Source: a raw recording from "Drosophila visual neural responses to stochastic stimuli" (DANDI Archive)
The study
The authors image neurons of the motion-detection circuit in the optic lobe of living fruit flies during visual stimulation. They alter ion channel expression in single cell types to ask how the timing of excitatory and inhibitory inputs affects the speed tuning of direction-selective T4 (light edges) and T5 (dark edges) cells.

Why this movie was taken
It is one of many recordings collected to compare manipulated flies with controls. By its label this female is a genetic control, with a cac RNAi transgene but no target cell type. T4 and T5 express GCaMP6f (brighter when calcium rises), imaged by two-photon at 930 nm. Left: fluorescence, fixed contrast. Right: dF/F against each pixel's 25th percentile in the clip, from -34.3% (black) to +361.6% (white), dim pixels damped. The clip covers 0 to 59.69 s in 195 frames, each averaging 4 raw frames (about 0.31 s at the stated 13 Hz; a header saying 3 Hz is taken as an error), so faster changes are blurred. It is the first 780 of 12762 raw frames. The stimulus shown and its times are not stored; scale is unknown; orientation may be rotated or mirrored. Frames seem already motion-corrected, which can leave black margins and jumps; horizontal stripes or uniform flicker are probably stray stimulus light. Bleaching is not corrected. The clip was not chosen for its content and may be uneventful.

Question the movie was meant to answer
Does calcium signal in the T4 and T5 neurons of this control fly change during the clip, and if so where and when?

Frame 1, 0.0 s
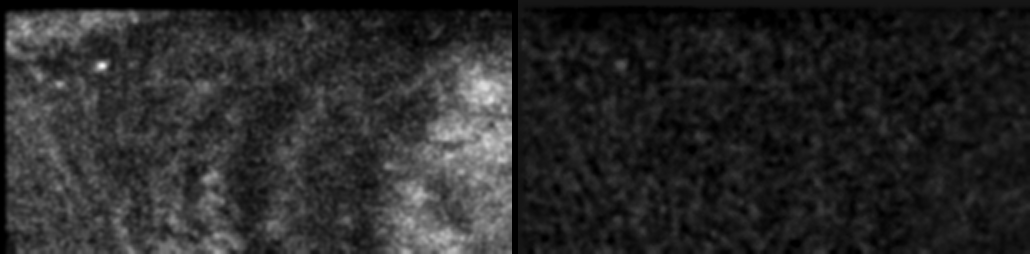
T4 and T5 neurons are the first strongly direction-selective cells in the fly's motion pathway. From other work, T4 dendrites in the medulla's innermost layer compare light-edge signals from neighbouring points in visual space, and T5 dendrites in the outer lobula do so for dark edges. Excitatory and inhibitory inputs arrive with different delays, so motion in the preferred direction depolarises the cell and calcium enters. Both types send axons to the lobula plate, where four layers each collect one preferred direction. The study asks how the kinetics of those inputs set speed tuning. The *cac* transgene targets a voltage-gated calcium channel, but without a driver for it this control should keep normal channels, and its responses provide the baseline.

At the start the population looks quiet: the dF/F map holds only fine, scattered grain, and no layer or group of terminals stands out. GCaMP6f still outlines the tissue, with a dense bright mass along one side and fainter curved bands across the middle. The bands are probably neuropil layers, perhaps of the lobula plate, but the frame cannot settle that. Resting brightness reflects indicator amount and process density as well as calcium, so the bright mass and the small bright spot near the opposite corner need not be active.

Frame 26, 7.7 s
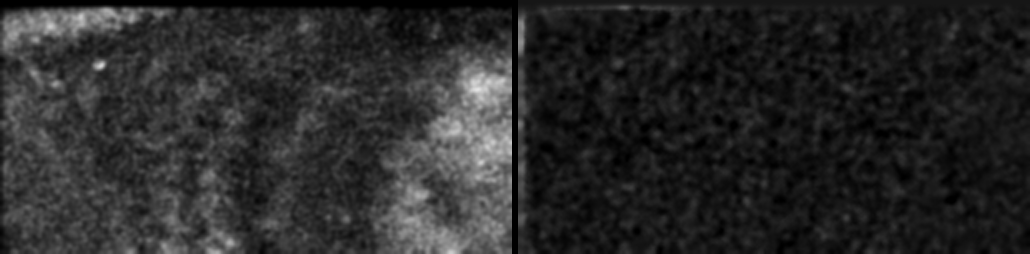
The T4 and T5 population stays quiet through these eight seconds: no layer, band or group of terminals rises above the fine grain of the dF/F map, and the dense GCaMP6f mass and the curved bands hold their brightness. In other work, these cells signal little calcium at rest, because calcium entry rises steeply only once excitation depolarises them enough. The silence would therefore fit a blank or static screen, or motion that does not drive the cells in this plane. Without stimulus times, it cannot be read as a failure to respond.

The small bright spot dims after the first second or so, then partly recovers, changing shape as it does. It is probably a compact process or cell fragment drifting slightly through the focal plane, since its neighbours show no matching calcium rise. The thin bright rim now along the dF/F borders follows the shifting motion-correction margin and is not neural activity.

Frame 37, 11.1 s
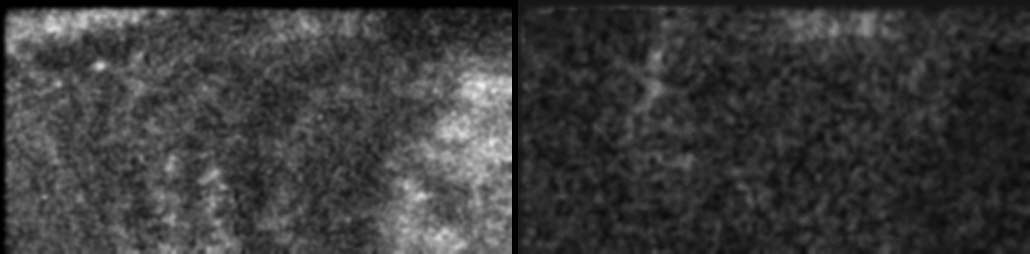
The quiet period ends here: small groups of T4 or T5 processes show the clip's first localised dF/F rises. A faint patch appears near the tissue edge at about 9 s, then a short oblique streak close by at 9.8 s. By 11.1 s a thin, apparently branching process and a broader patch at that edge stand out together, while the dense GCaMP6f mass shows no matching rise.

Brief rises that change place are what a retinotopic array would give as edges reach different points in visual space, each depolarising only the cells viewing that point and opening their calcium channels. That is probably the cause, but without stimulus times it stays a guess. The branching process is the more convincing case; the edge patch could partly be tissue shifting into the plane. The grain also brightens across the whole map from about 9 s, which is more likely stray screen light than calcium, and might mean the stimulus changed.

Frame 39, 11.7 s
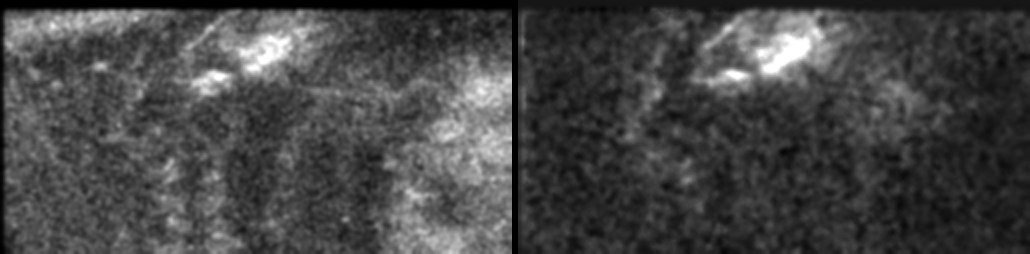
A cluster of T4 or T5 processes at the tissue edge now responds strongly: the faint patch flares by 11.4 s, and by 11.7 s GCaMP6f reports its brightest signal so far. Calcium has probably climbed because depolarisation opened voltage-gated calcium channels, which this control should still have.

The active zone also spreads away from the dense mass: at 11.7 s a second compact focus and a thin process light up beside the first, toward the branching process, which stays only weakly raised. Meanwhile, a short streak on the dense-mass side appears at 11.4 s and mostly fades within one frame. Neighbouring cells recruited in turn would produce this, perhaps as an edge crosses their receptive fields, though stimulus timing is unknown.

The small bright spot and the dense mass hold their positions, so the tissue shift I suggested for the edge patch now looks less likely, although local focus drift is not excluded. The dense mass shows no comparable rise, so the response remains local.

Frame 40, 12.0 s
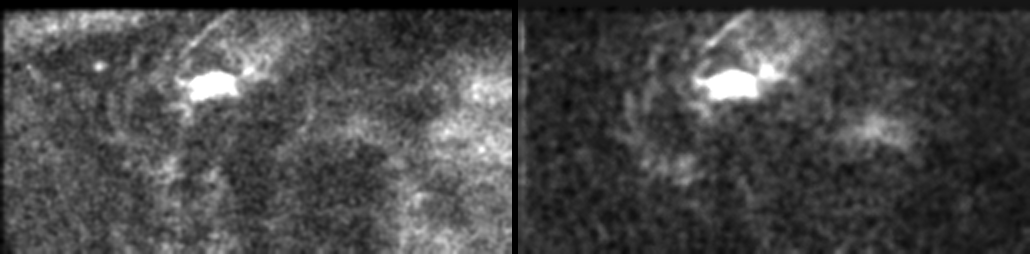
The response passes from one group of T4 or T5 processes to its neighbours within a single 0.31 s frame. The patch at the tissue edge falls to a weak glow with one small focus left, while the compact focus beside it grows and saturates the display. The active zone thus continues away from the dense mass. GCaMP6f can lose much of its signal this fast once calcium entry stops, so one group is probably repolarising as the next depolarises, perhaps because an edge has moved on across the eye.

A second, weaker zone now stands out beside the dense mass. Its diffuse precursor was already present at 11.7 s, so my description of a purely local response was too narrow. It shifts inward as it sharpens, and faint processes beyond the main focus also brighten.

The small bright spot and the thin oblique process stay in place, arguing against sideways movement. The abrupt handover could still include a change of focal depth.

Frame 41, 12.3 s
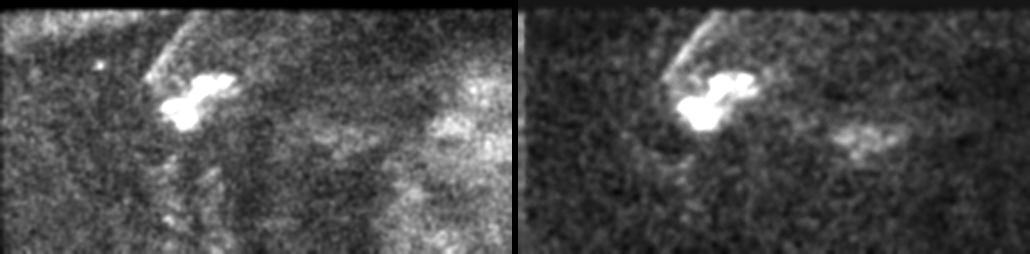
Activity takes another step through the T4 and T5 array, while the previous group has not yet switched off. A new group of processes deeper in the tissue and farther from the dense mass saturates the display, where only a faint streak lay at 12.0 s. The earlier focus persists beside it with part of its inner margin eroded, and the small focus at the tissue edge has nearly gone. The overlap could be slow GCaMP6f decay, averaging within the frame, or cells with overlapping receptive fields.

The weaker zone beside the dense mass also shifts slightly the same way. Two separate zones advancing together would suit motion sweeping a retinotopic map, though this remains a guess.

The bright oblique process now lies farther from the dense mass and reaches deeper, so my use of it as a fixed landmark no longer holds. A parallel neighbour may have become active, or local focus changed; the stationary small spot argues against whole-field sideways movement.

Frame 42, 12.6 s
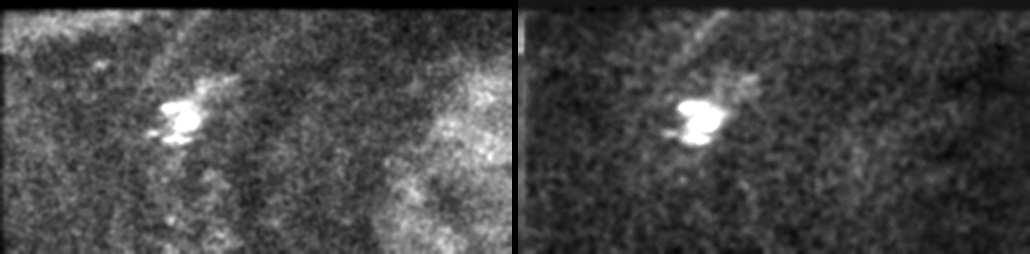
The handover to the deeper group of T4 or T5 processes is now almost complete. The focus nearer the tissue edge drops from saturation to a faint glow within one frame, while the deeper group still saturates the display. Its active area reaches slightly farther inward and gains a small side branch away from the dense mass, so the advance continues in a shorter step. Calcium entry has probably stopped in the trailing cells while the leading ones, or their immediate neighbours, remain depolarised.

The zone beside the dense mass fades to a diffuse trace, but that trace lies deeper than the patch did at 12.3 s. The two zones therefore still advance together even as the second one weakens, which supports one motion sweeping two parallel sets of retinotopically ordered processes, perhaps in different layers. The trace is faint, so this support is moderate.

The oblique process also dims sharply, as a brief calcium rise would. However, the small bright spot weakens and smears at the same moment, so a focus shift or tissue movement may contribute to these losses and to the group's frayed outline.

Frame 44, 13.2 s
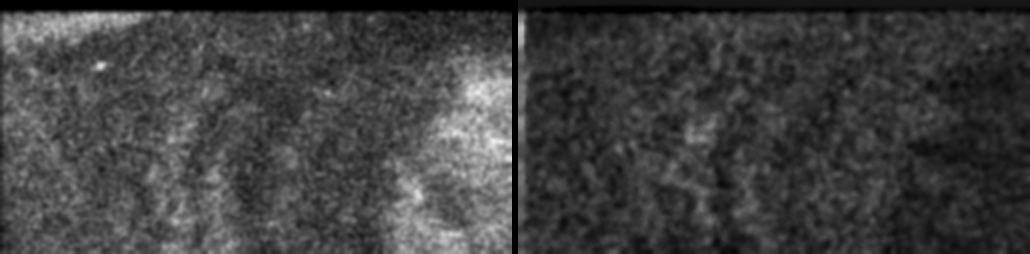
The response dies away in place. The deeper group of T4 or T5 processes falls from saturation to a ragged patch at 12.9 s, and by 13.2 s only a faint trace remains, with no new group taking over. Calcium entry has probably stopped as the cells repolarised, leaving pumps and buffers to clear what remains. A fall over a few tenths of a second suits GCaMP6f, but saturation hides the peak, so the decay rate cannot be measured. At 12.9 s, small foci on the side away from the dense mass outlast the centre, perhaps because those processes were recruited last.

The small bright spot sharpens again while the group fades, so the focus loss I raised is now a weaker explanation. The oblique process and the diffuse zone beside the dense mass have also faded, ending about two seconds of clear activity. The edge may have stopped, left these receptive fields or reached cells outside this plane.

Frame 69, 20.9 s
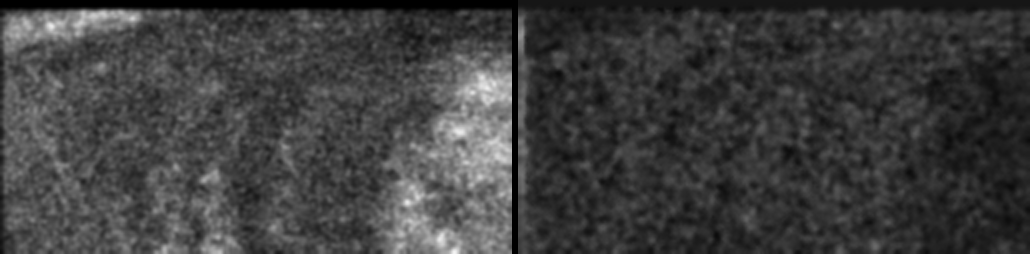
The T4 and T5 population has returned to rest. The last trace of the deeper group is gone by 14.5 s, and no sustained or repeated response stands out through 20.9 s. The recruited cells have probably repolarised, and pumps and buffers have cleared their calcium without a lasting after-response. The uniform brightening that began at about 9 s has meanwhile levelled off and stays. It adds nearly the same amount to the neuropil, the dense mass and the almost unlabelled corner, so it is stray screen light and not calcium. The cells are therefore probably quiet in front of a brighter screen that no longer changes, which fits neurons driven by moving edges more than by steady light. A response lasting only a frame or two could still have been missed.

At 18.5 s the dF/F map turns patchy along the curved bands, with bright and dark strips side by side, and is even again by 19.7 s. The tissue is briefly displaced at that moment, so these paired gains and losses are not calcium entry.

The small bright spot lasts until 19.7 s but has almost vanished at 20.9 s, while a thin process near the middle becomes clearer in the fluorescence without a distinct dF/F rise. A slight focus change probably explains both. The dense mass flickers in texture but shows no sustained calcium rise.

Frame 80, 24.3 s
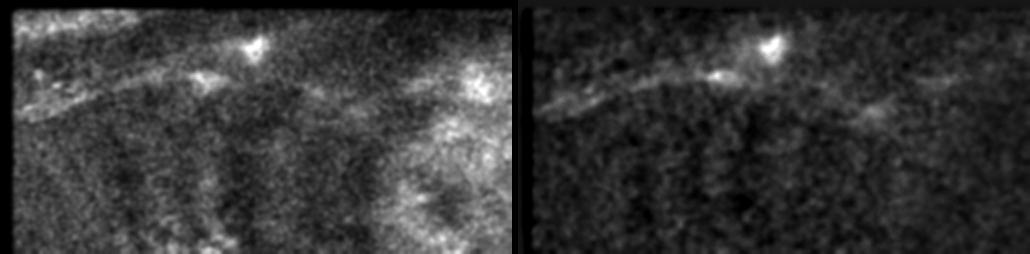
A second, much broader response recruits T4 or T5 processes across most of the field's width. They stay quiet through 22.8 s; at 23.1 s a short streak rises near the side opposite the dense mass. By 23.7 s GCaMP6f lights a continuous oblique row from there to the tissue edge, with a weaker limb bending toward the dense mass. By 24.3 s the row lies deeper and is patchier, with one focus saturating the display close to its former line.

A row of retinotopically ordered cells depolarising together, then handing over to a parallel row, is probably what a long edge crossing the eye would produce. The inward advance echoes the first episode. The stray screen light now falls, from about 21 s, whereas it rose before and during the first episode. A light edge may therefore have swept the screen then and a dark edge now. T4 cells respond to moving brightness increments and T5 cells to decrements [PMC5582866], so T4 may have dominated the first response and T5 this one, although no label separates them here.

Tissue movement may add to the last step, since the margin jumps and the dense mass changes texture at 24.3 s. The deeper curved bands stay near their places without brightening, which makes displacement alone less likely.

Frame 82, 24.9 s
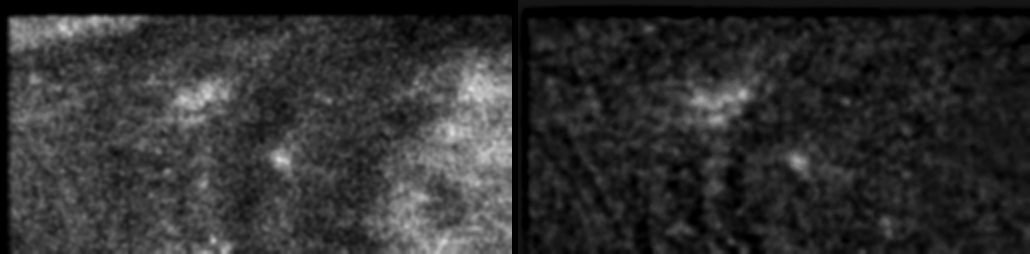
The broad response narrows to one group of T4 or T5 processes and then starts to decay. By 24.6 s the saturating focus near the tissue edge has dropped to a weak glow, while the smaller focus beside it, deeper and farther from the dense mass, has swollen into a broad patch with a saturated core. The rest of the row and the limb toward the dense mass fade almost completely. This handover runs in the same direction as in the first episode, so a similar stimulus may have crossed these receptive fields in a similar order, though stimulus timing is unknown.

By 24.9 s the swollen group is a ragged, dimmer patch, probably because its cells are repolarising and clearing calcium. A new compact focus appears deeper and toward the dense mass, off the line of advance. It may be another active process, but one frame cannot exclude a structure drifting into focus, since the margin has shifted and paired light and dark streaks now mark the dF/F map.

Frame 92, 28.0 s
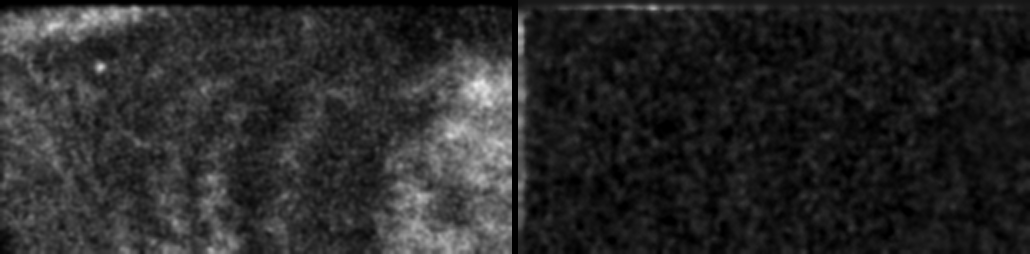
The second response takes a last step before the T4 and T5 population returns to rest. At 25.2 s the main group lies deeper again and is more diffuse. The compact focus grows well beyond its size at 24.9 s and stretches toward the dense mass, becoming the brightest activity in the field. That growth and spread make calcium entry into neighbouring processes more likely than the passing focus drift I considered. By 25.5 s GCaMP6f shows only two weak remnants, one an open-centred patch at the end of the main course and the other at the compact focus. Both are gone by 25.8 s, probably as the cells repolarise and clear their calcium, and no layer or group rises again through 28.0 s.

The main group has followed almost the same course as in the first episode, from near the tissue edge inward and away from the dense mass, at about the same pace of some 1.2 s. Clear activity again lasted about two and a half seconds. The same retinotopic strip was therefore probably swept in the same direction both times. The stray screen light has by now fallen back to its starting level.

The small bright spot returns sharply by 28.0 s without a matching dF/F rise, so the focal plane has probably shifted back.

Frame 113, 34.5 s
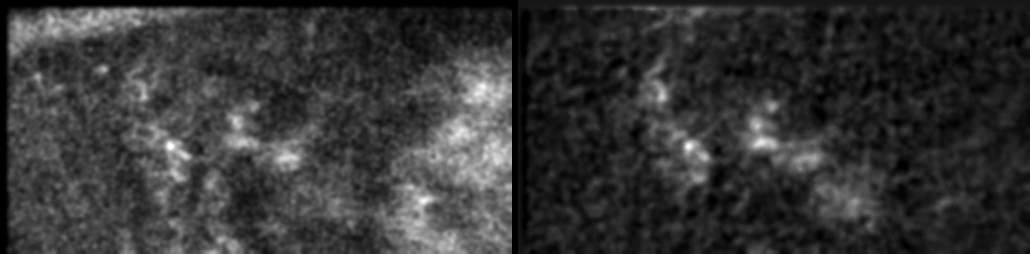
A third response starts in one small group of T4 or T5 processes and then recruits several deeper groups. The population rests through 33.2 s; at 33.5 s a compact pair of foci rises between the tissue edge and the middle of the field, and it holds its place at 33.8 s. By 34.2 s it has faded while weak activity appears deeper on both sides of it. By 34.5 s one chain of foci stands out on the side away from the dense mass. Another starts across a quiet gap and runs obliquely toward the dense mass, ending in a diffuse patch short of it.

One group thus gives way to two roughly parallel rows within about a second, probably because an extended pattern reaches more receptive fields. The rows could also be different layers or compartments of the same cells, which this plane cannot separate.

The three episodes begin about 10 to 12 s apart, which favours repeated stimulation over random activity, although the pattern of active cells differs each time. The stray screen light is starting to rise again at about 34 s, as it did before the first response. A similar margin shift at 32.3 s produced no such foci, and the dense mass shows no comparable dF/F rise, so displacement alone is an unlikely cause.

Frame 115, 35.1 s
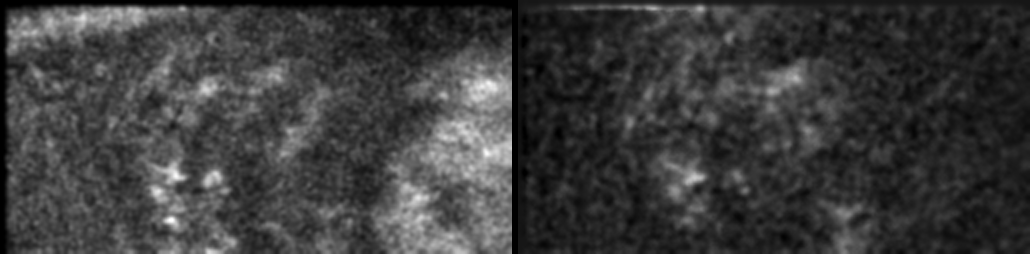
The third response weakens and breaks up as active T4 or T5 processes hand over to neighbours, but not in one common direction. By 34.8 s the strong foci beside the quiet gap give way to a diffuse patch. By 35.1 s that patch has become a short oblique streak farther from their original line, while the focus next along the row toward the dense mass shifts a little the same way and then fades. In the other chain, one end dissolves into faint thin processes, while activity persists at the opposite end.

No single sideways shift explains these opposite changes. The groups may be responding to different parts of a pattern, or belong to layers with different preferred directions. The diffuse patch short of the dense mass dims by 34.8 s, and a weak new one appears beyond it at 35.1 s.

Some of the loss may be focus drift, because the small bright spot also fades and the dense mass changes outline. Several foci in the persisting cluster are brighter in fluorescence than in dF/F, so resting GCaMP6f probably contributes to them.

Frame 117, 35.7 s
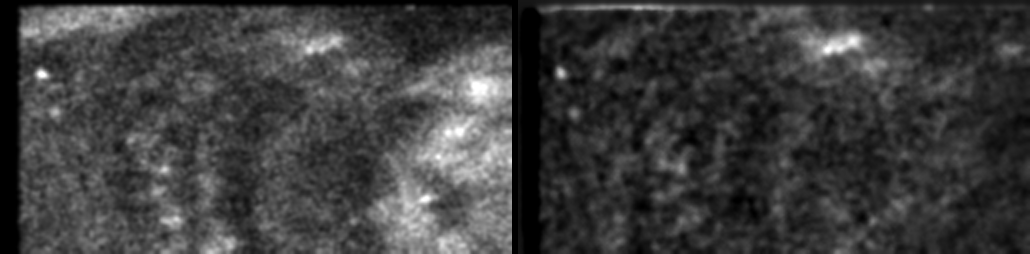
The third response concentrates into one group of T4 or T5 processes while the others fall quiet. The oblique streak lengthens by 35.4 s. By 35.7 s its trailing part has faded, and a shorter row of foci lies farther along the same course, nearer the tissue edge and the dense mass, with much stronger GCaMP6f signal and a weak companion patch on the mass side. I described this response as weakening, but this branch was still building. Successive neighbours are probably depolarising and admitting calcium as the stimulus reaches their receptive fields, with the leading group most strongly driven. Its edgeward course reverses the inward advance of the first two episodes, so the stimulus may be moving the other way here.

The chain away from the dense mass holds through 35.4 s, then drops to traces, and the new weak patch nearer the mass fades too. Repolarisation would explain both, but focus probably contributes: the dense mass changes texture and the margin widens by 35.7 s, and a small spot nearer the field's border than the usual one brightens. That spot is probably a separate structure drifting into the plane, since the surrounding tissue has not moved sideways with it, so its dF/F rise is not activity. The streak had already been advancing over earlier frames, which favours calcium activity there.

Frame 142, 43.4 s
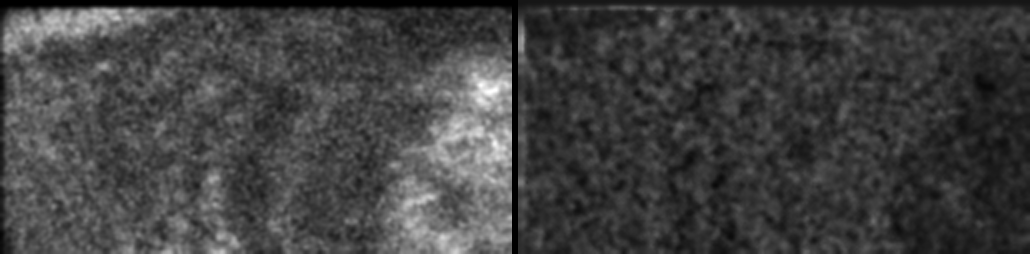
The third response ends and the T4 and T5 population returns to rest. At 36.0 s the row near the tissue edge is already much dimmer, and a few foci in the deeper bands still show a dF/F rise at the end of the other chain. Only traces remain at 36.3 s, and all are gone by 36.9 s. The two ends of the activity thus finished far apart, one near the edge and one deep. These cells have probably repolarised and cleared their calcium within about a second, as in the earlier episodes. No layer or group stands out in the frames through 43.4 s, though a response lasting only a frame or two could have been missed. The stray screen light keeps climbing until about 38.5 s and then holds, so the cells are again quiet in front of a steadily brighter screen.

After the response, a column in the deeper bands remains visible in GCaMP6f fluorescence, so its brightness is then mostly resting indicator. The dF/F map turns patchy along the bands at 39.7 and 41.8 s as the tissue is briefly displaced, and the small bright spot is nearly lost by 43.4 s, so movement and focus drift continue.

Such quiet gaps have separated all three responses. If a repeating stimulus drives them, the next response would be due at roughly 46 s, which offers a test of that idea.

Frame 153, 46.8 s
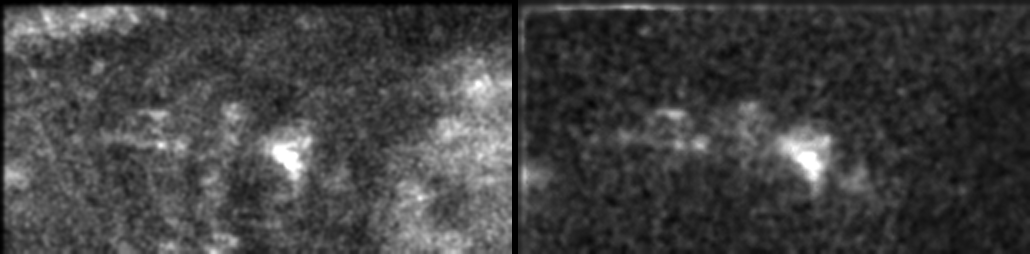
A fourth response begins on the schedule I predicted. T4 or T5 processes are quiet through 46.2 s. At 46.5 s a compact focus between the middle of the field and the dense mass rises first, with weaker activity on the side away from the mass. By 46.8 s several groups show raised calcium. This makes repeated stimulation at roughly 12 s intervals more convincing. The stray screen light begins to fall at about 45.5 s, as it did before the second response, so a darkening stimulus again seems to precede the activity.

Depolarisation has probably opened calcium channels most strongly in the first focus, now a wedge-shaped group whose core saturates the display and tapers deeper. Weaker activity extends on both sides: a faint patch toward the dense mass and, away from it, a diffuse patch and two thin, roughly parallel rows of foci. Another weak patch lies at the far side. The wedge leads and remains the strongest, so an extended pattern probably drives these cells unequally according to their preferred direction and receptive field position.

The dense mass dims and changes texture, so focus has probably shifted too. However, the wedge brightens far more than any drift did during the quiet gaps, favouring calcium entry there.

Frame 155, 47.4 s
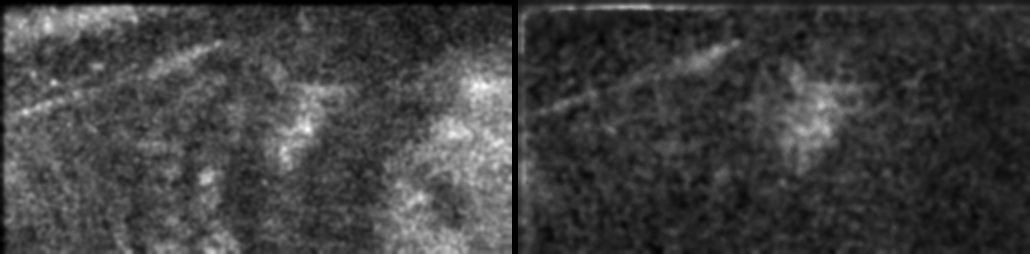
The fourth response weakens while activity shifts within the T4 or T5 array. The wedge loses its saturated core by 47.1 s and turns ragged as its upper part reaches toward the tissue edge. By 47.4 s GCaMP6f shows only a broad, weaker patch extending farther that way and slightly toward the dense mass. The deeper cells are probably repolarising as neighbours nearer the edge become weakly active. This runs opposite to the inward advance of the first two episodes and matches the edgeward branch of the third, so a reversed motion direction is possible, though unproven.

The paired rows fade by 47.1 s. The focus beside the wedge outlasts them, as does the far-side patch, and both are largely lost by 47.4 s.

A long, thin oblique process then rises away from the dense mass. It lies along nearly the same line as the far part of the row that was active at about 24 s, also while the screen light was falling, and that line was not raised in the first or third response. Recurrence in the same phase of the stimulus makes a calcium-filled neurite or bundle more likely than a process drifting into focus, though drift may add to it. The dense mass stays in place, so sideways movement alone does not explain the wedge's shift.

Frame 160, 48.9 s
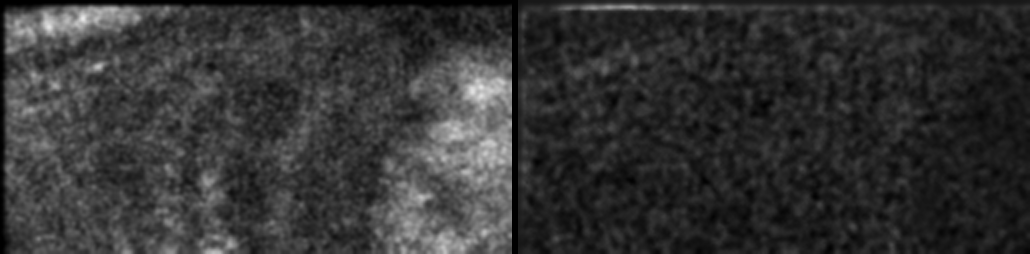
The fourth response flares once more before it ends, so I was too early in calling it weakening. By 47.7 s the diffuse T4 or T5 activity condenses into a sharp, three-limbed process with a saturated stem, nearer the tissue edge than the original wedge. The edgeward shift thus continues, probably as a last group depolarises while the deeper cells repolarise. By 48.0 s the same three limbs remain but are much dimmer, and by 48.3 s they are almost gone. Loss of signal in place suits calcium clearance better than sideways movement. The shape could be one branching neurite or several processes meeting around unlabelled structures.

The long oblique process strengthens and looks like two parallel strands at 47.7 s, then fades more slowly, leaving only a trace at 48.9 s. That could be slower calcium clearance in neurites, but focus drift remains possible as nearby spots and the curved bands change in clarity. The array is otherwise quiet again, after about a second and a half of clear activity.

